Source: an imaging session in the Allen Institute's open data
# Seen in time, licked too late: a change signal in the deeper visual cortex of a running mouse

By the official score, this mouse noticed about half of the picture changes it was shown. Its legs say otherwise. It ran for most of the hour, and at 87% of changes it braked to a halt, typically losing half its speed within a quarter of a second. The lick that counted as its answer came much later, and often just missed the deadline.

That habit separates three things that usually arrive together: seeing a change, acting on it, and being paid for it. Excitatory neurons in four visual areas treated them very differently. Deeper cells marked the change with a burst, whether or not the mouse acted, while most cells above them hardly marked it. Stops made without a change came with almost no burst. And while the mouse stood drinking, activity across the four areas fell by about 70%, more than standing still alone produced.

## The circuit and the experiment

Primary visual cortex (V1) receives the eye's signals through the thalamus and passes them to a ring of higher visual areas. Three of those were recorded together with V1: the lateromedial (LM), anterolateral (AL) and anteromedial (AM) areas. Their excitatory cells carry the output of each area, and local inhibitory cells control how strongly they respond.

The mouse, a male of four and a half months, made the calcium indicator GCaMP6f in its excitatory neurons. A two-photon microscope followed 738 of them about 11 times a second, in one field at each of two depths in each area. There were 321 "upper" cells at about 175 µm and 417 "deep" cells at a nominal 275 µm. "Activity" below means firing inferred from calcium, with each cell scaled to its own variability.

One of eight natural pictures flashed for 0.25 s every 0.75 s, with grey in between. The picture repeated until it changed. A lick within about 0.75 s of the change earned water, and licking too early postponed the change. On 180 occasions a flash was left out. This was the mouse's fourth session with this set of pictures, introduced after training, so they were recently learned but no longer new. The session ended with grey screen and a natural film, without water. All measurements come from this one session.

## The mouse answers with its legs first

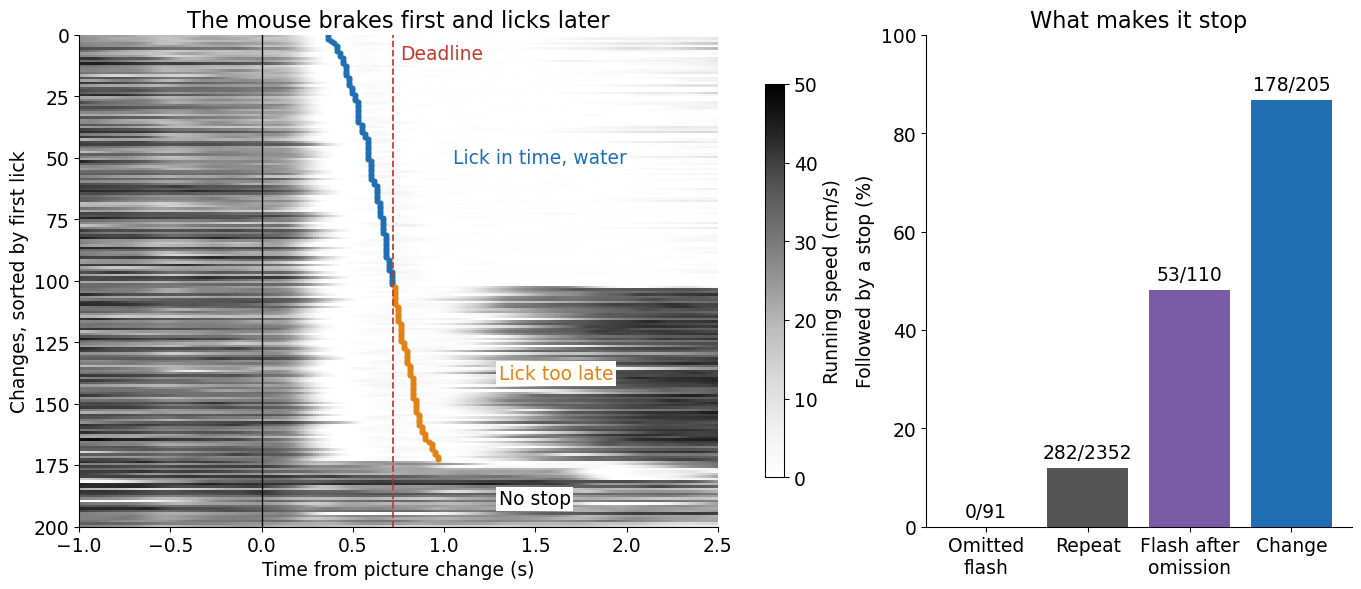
Of 210 scored changes, 109 were hits and 101 were misses. But in 71 of those misses the mouse stopped and licked within a quarter of a second after the deadline. In the figure, the white band of standstill begins at nearly the same moment on rewarded and late trials. Speed had halved by a median of 0.23 s on hits and 0.25 s on late trials, whereas the first lick came at 0.59 s and 0.82 s.

Counting a stop as the answer, the mouse responded to 178 of the 205 changes that arrived while it ran. It also stopped at 12% of ordinary repeats, and 95% of these false alarms led to a lick. Stops came about every six seconds, and their likelihood grew with waiting, from 3% of repeats within about three seconds of the last stop to about 20% after five to ten. At that same wait, changes drew a stop 89% of the time, so timing alone cannot explain the performance.

Most of the misses were therefore slow answers, and the time was lost after the halt. The faster the mouse had been running, the later it licked (rank correlation 0.36). It may have needed longer to settle, or simply been less ready to answer.

## Deep cells mark the change and most upper cells do not

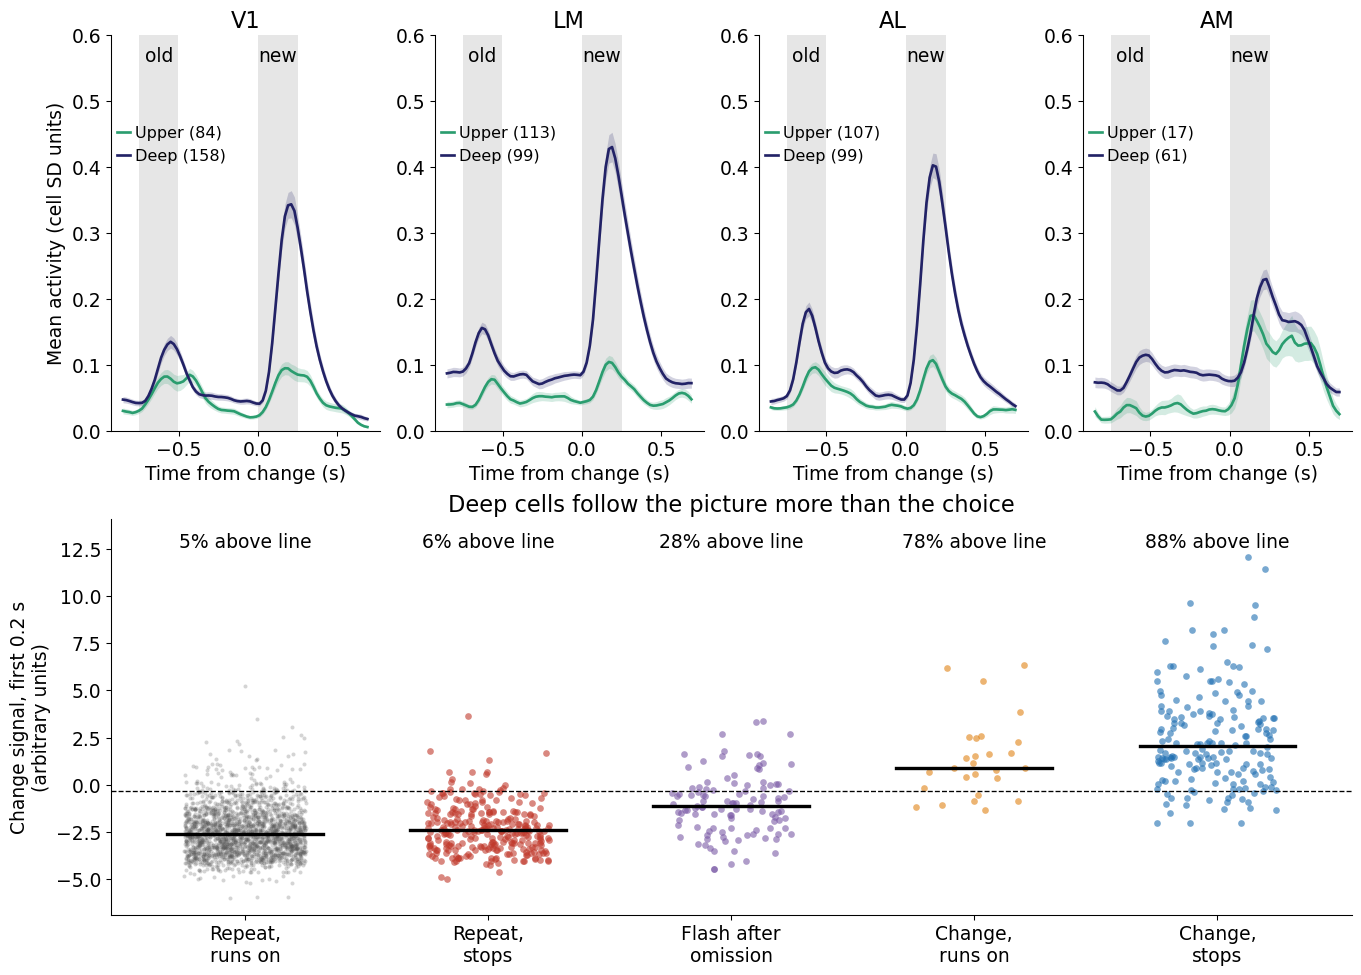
Deep cells were 2.4 times as active at a changed picture as at the flash before it (95% interval 2.2 to 2.6). Upper cells were only 1.2 times as active (1.1 to 1.4). The contrast appeared separately in V1 (2.4 against 1.1), LM (2.8 against 1.4) and AL (2.3 against 1.0). AM was the exception: its deep cells gave 1.8 and its upper cells 4.3, but there were only 17 upper cells, two of them individually significant.

In all, 129 deep cells (31%) responded significantly more to a picture when it was a change than when it was the last repeat before one. Only 3 to 7% of upper cells did so, depending on the measure, and 3 to 4% did the opposite. The burst was no general alarm. Two thirds of those 129 deep cells reached half their best response for just one picture, and on separate trials the preferred picture drove them 13 times as strongly as the others. Each picture called up its own small group of cells. The boost was also brief. When the mouse ran straight through a change, deep activity went from 2.1 times its usual level on the first flash to 1.1 on the second.

The upper cells were working. A quarter of them followed the film reproducibly, as did 38% of deep cells. The 67 upper cells that told repeated pictures apart simply gained nothing when their favourite was new (a ratio of 0.8, against 1.9 for such cells in the deep planes). The depth difference held among cells matched for noise or overall activity, in each third of the session, with or without correction for the glow of surrounding tissue, and on changes without braking. The upper population did carry some information, enough to flag about half of the changes, against nearly nine in ten for the deep one.

The probable mechanism is adaptation specific to each picture. Synapses used by the repeating picture weaken, and a new picture arrives through rested ones. Hu and colleagues (2021, PLoS Computational Biology) showed that a network with depressing synapses reproduces both cortical responses and mouse errors in this task. The surprise here is how unevenly that memory is spread over depth. A depth of 275 µm would normally mean the bottom of layer 2/3 or the top of layer 4. But the deep cell bodies in LM, AL and AM had outlines 35 to 53% larger in area than the upper ones, so my guess is that these planes reached the large pyramidal cells of layer 5. In V1, however, the cell sizes were similar and the contrast was just as clear.

## The burst starts early and builds while the picture is on

The deep burst reached half height about 0.10 s after the new picture appeared and peaked at 0.19 s, about half a second before the typical lick. The mouse had lost a fifth of its speed by 0.17 s and half by 0.24 s. Only the rising edge of the burst thus comes early enough to help trigger the brake.

V1, LM and AL rose within about 20 ms of each other, too close to put in order. Deep AM followed 20 to 40 ms later, which fits its usual place higher in the visual hierarchy.

Within an ordinary flash cycle, cells took turns. Of 436 cells with a reproducible time course, 230 peaked during or just after the picture, 137 in the quarter second that followed, and 69 late in the grey gap or as the next picture arrived. Among deep cells, the first group was boosted 2.2-fold by a change. The second group, which probably responds to the picture's disappearance, joined the burst too: while a new picture was on, it was 2.4 times as active as at a repeat. Its usual later response barely grew (1.1-fold), but by then the mouse had stopped, and stops at repeats weakened that response by about 30%.

Across deep cells, the boost grew during the flash, from 1.7-fold between 0.05 and 0.15 s to 2.8-fold over the next 0.2 s. It grew even when the mouse ran on. Repetition therefore cuts the later part of the response more than its start. Perhaps connections within the cortex amplify the initial advantage of a rested input.

## Errors are mostly not failures of the burst

If these cells dictated the choice, the burst should vanish when the mouse ignores a change and appear when it stops by mistake. The lower panel of the figure above shows that, for the most part, neither happened. It gives a weighted sum of deep activity in the first 0.2 s, with the weights learned on other trials and a threshold that 5% of uneventful repeats exceed.

This signal crossed threshold on 88% of the changes at which the mouse stopped, and on 21 of the 27 (78%) that it ran through. The population identified the new picture correctly on all 27. For the same picture, the signal was about a fifth smaller on ignored changes, a borderline difference with so few trials. False alarms crossed threshold only 6% of the time, although the braking was just as quick as at real changes. Deep cells were just 5 to 10% more active on them than on other repeats.

One picture accounted for 14 of the 27 ignored changes. The mouse stopped for it on 48% of occasions, against 93% for the other seven, and it drew the fewest false alarms too (3% against 13%). It evoked the weakest change response in deep V1, which may matter. Yet the picture with the weakest response across all deep cells stopped the mouse 23 times out of 24.

What did foretell a false alarm was the state of the animal. Just before the flash, it was already running more slowly, at a median of 27 cm/s against 36. Recent speed, waiting time and pupil size predicted the stop with a score of 0.82, where 0.5 is chance and 1 is perfect, and speed alone did almost as well. Cortical activity just before the flash scored 0.66 and added nothing to them. The same behavioural signs partly predicted which real changes would be answered (0.69).

A plausible reading is that visual cortex supplies the evidence, and that circuits elsewhere combine it with a growing readiness to stop. When readiness is high, an ordinary flash is enough.

## A few cells in the higher areas fill the gaps

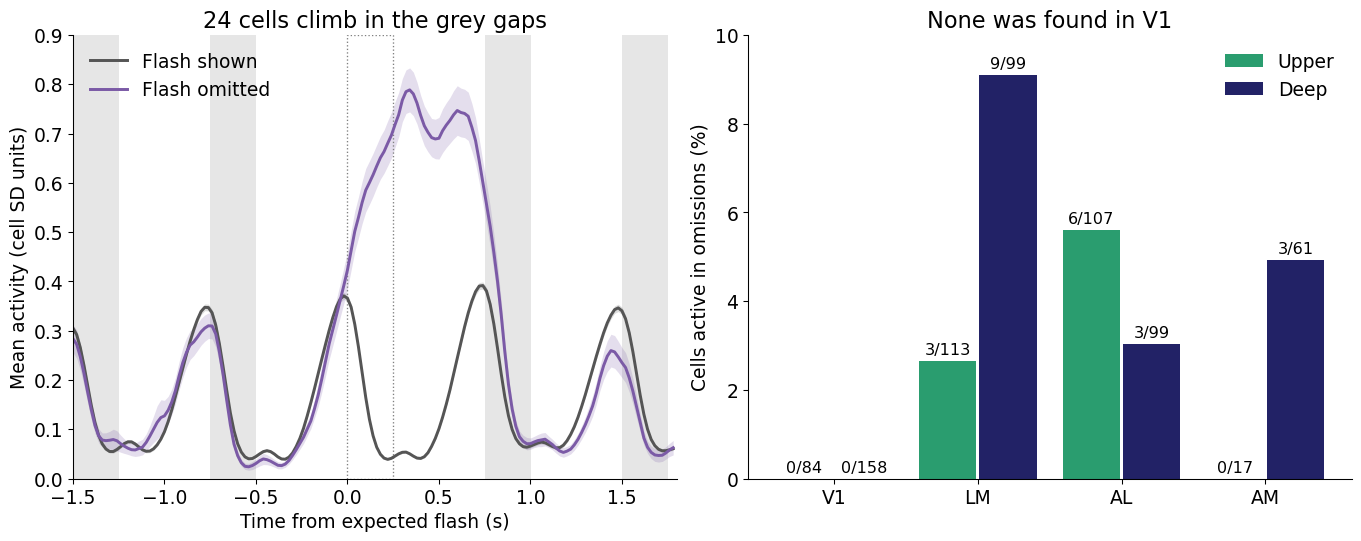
Twenty-four cells became significantly more active when a flash was omitted. All lay in the higher areas, where they made up 5% of 496 cells. None of the 242 V1 cells qualified, and at most two did over other time windows. They were commonest in deep LM, at 9 of 99, and the most reliable of them fired during 84% of omissions.

They look like detectors of a broken prediction, but their activity starts too early for that. In 22 of the 24, it also climbed during ordinary grey gaps. The climb began about 0.25 s after the picture went off, and the next picture cut it down within about 0.15 s. When no picture came, the climb simply continued, levelling off at twice its usual peak until the flashes returned. Electrodes reveal such ramps in this task too, V1 included (Nitzan and Buzsáki, 2025, Science Advances), so their scarcity in V1 here may reflect the cells sampled.

The simplest mechanism is release from inhibition: each picture suppresses these cells, and they escape as the suppression fades. Their activity during omissions was more than twice that during minutes of plain grey screen, so a rebound or some task-related drive probably contributes as well. Garrett and colleagues (2020, eLife) described this ramping pattern in VIP inhibitory neurons with familiar pictures, and found it rare in excitatory cells. VIP neurons inhibit other inhibitory neurons, so these 24 cells may be among those they release. That link is a guess.

The climb was 18% higher before false alarms, but the difference disappeared between moments matched for the mouse's behavioural state. Nor did the omission itself prompt action. The mouse stopped at none of 91 omissions met while running, then stopped at 48% of the flashes that followed one. Hu and colleagues reported the same pattern in licking. Here the returning picture drove deep cells 1.3 times as strongly as an ordinary repeat, and the change signal crossed threshold on 28% of these flashes. A longer rest may let the synapses partly recover, so that the old picture looks slightly new. That could explain why stops were so common, but hardly which flashes drew them. Deep cells were more active with a stop than without (1.4 against 1.2 times), yet the early change signal crossed threshold about as often either way.

## The cortex goes quiet during drinking

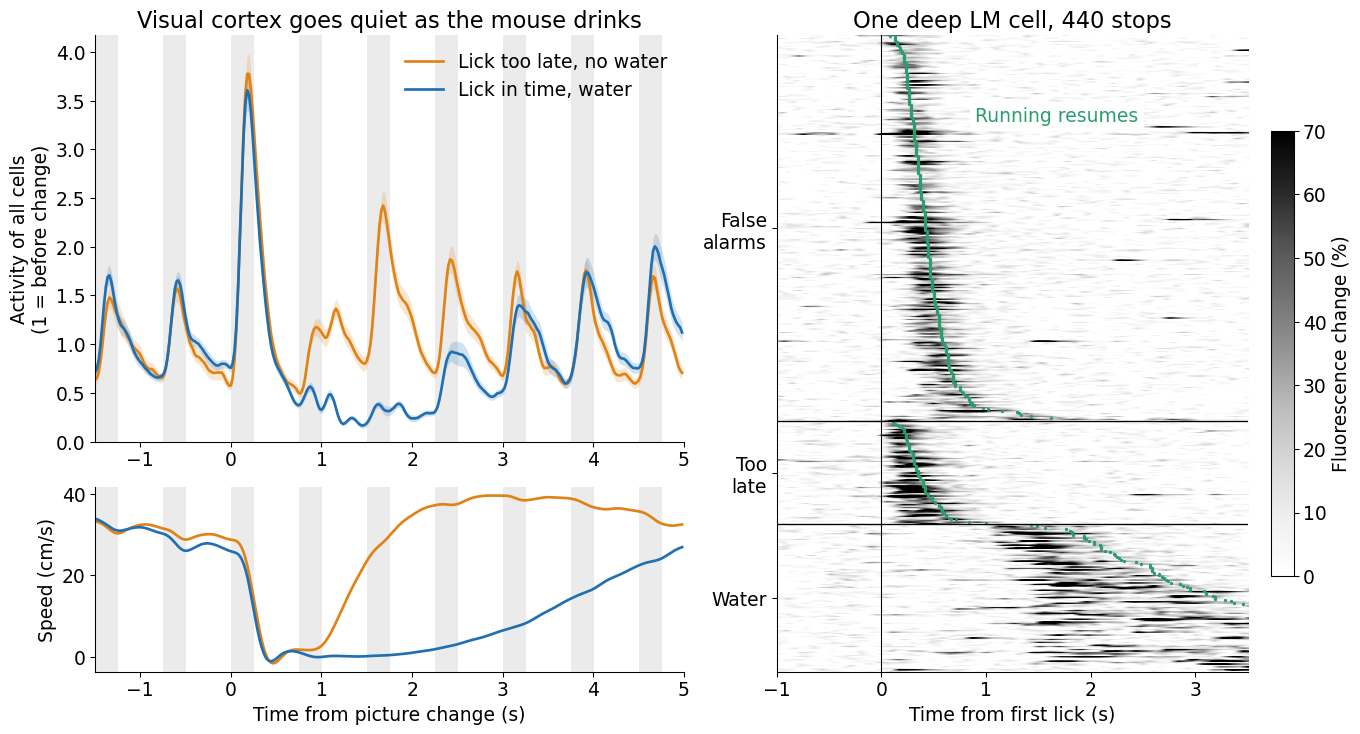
The late licks provide a natural experiment. On hits and late trials the mouse saw a change, produced nearly the same burst, stopped and licked. Only on hits did water follow.

Between 1 and 2.25 s after a rewarded change, activity fell to 29% of its earlier level, although the pictures kept flashing. After a late lick it rose to 132%. The split was just as sharp for licks within about 0.1 s on either side of the deadline. With water, 216 cells were significantly less active than without it, and only five were more active. Every recorded population was affected, from deep V1, which fell to 10%, to deep AM, which fell to 50%. The eye stayed open and the average gaze did not shift, though the pupil lost about a tenth of its area.

Running is known to strengthen visual responses, and it probably explains much of this. After a dry lick the mouse was running again within about 0.4 s, whereas water held it for about 3 s. During the film, with no water on offer, the same scenes evoked only half as much activity when the mouse stood as when it ran.

Early drinking was quieter still. Flashes then evoked about 25% of the normal response, against 55 to 99%, depending on the measure, during brief unrewarded halts, when the mouse was usually about to run. More tellingly, during the 46 longest drinks, activity recovered from 25% to 64% while the mouse was still stationary and still licking, with its pupil still narrowed.

The first two seconds of consumption therefore seem to add a dip of their own to the effect of standing still. Electrical recordings in the same task also found mainly suppression around reward, with its predominance falling from V1 to AM (Souza and colleagues, 2026, Frontiers in Behavioral Neuroscience). A brief withdrawal of arousal-related drive, or active inhibition during swallowing, could produce it. This session cannot separate the value of the water from the act of drinking it.

## Three cells that follow the stop

A few neurons in these visual areas were tied closely to the action. The most striking, in deep LM, is shown on the right of the last figure. It fired within 0.6 s of the first lick on 86% of late trials and 67% of false alarms, but on only 7% of rewarded trials. During steady running it fired in about 1% of comparable intervals. Its response was some ten times larger than the signal in the surrounding tissue.

It is tempting to call this a disappointment cell. It responded more strongly after a real change went unpaid than after a false alarm. On three quarters of rewarded trials it fired after a delay of one to 2.5 s, perhaps as the drop ran out. But its peak after dry licks also came 0.10 to 0.16 s before running resumed, and it fired before 22 of 49 running starts outside the task, most of them close to a lick. It may equally report a movement, such as pulling back from the spout.

Two deep AM cells bracketed the halt. One fired as the mouse came to rest, on just over half of the stops at changes but on only 2 of the 27 changes it ran through. It was three times as active for stops at changes as for false alarms, and strongly favoured one picture, so it appears to combine vision with braking. The other fired just after running resumed, on 61 to 69% of restarts, whether or not there had been water. Such cells probably receive motor or bodily signals from outside the visual system. They were picked as extremes and say little about how common their kind is.

## What the session suggests

In this mouse, a few sessions into a new picture set, deeper excitatory cells of V1, LM and AL reported which picture had just appeared and whether it differed from the last, within about a fifth of a second. That report was largely the same whether the animal went on to succeed, answer late or do nothing. The large difference between a "hit" and a "miss" came afterwards, when the mouse either stood and drank or ran on. Whether the deep burst actually drives the brake would take silencing those cells to find out, and whether the split by depth is general would take more mice.

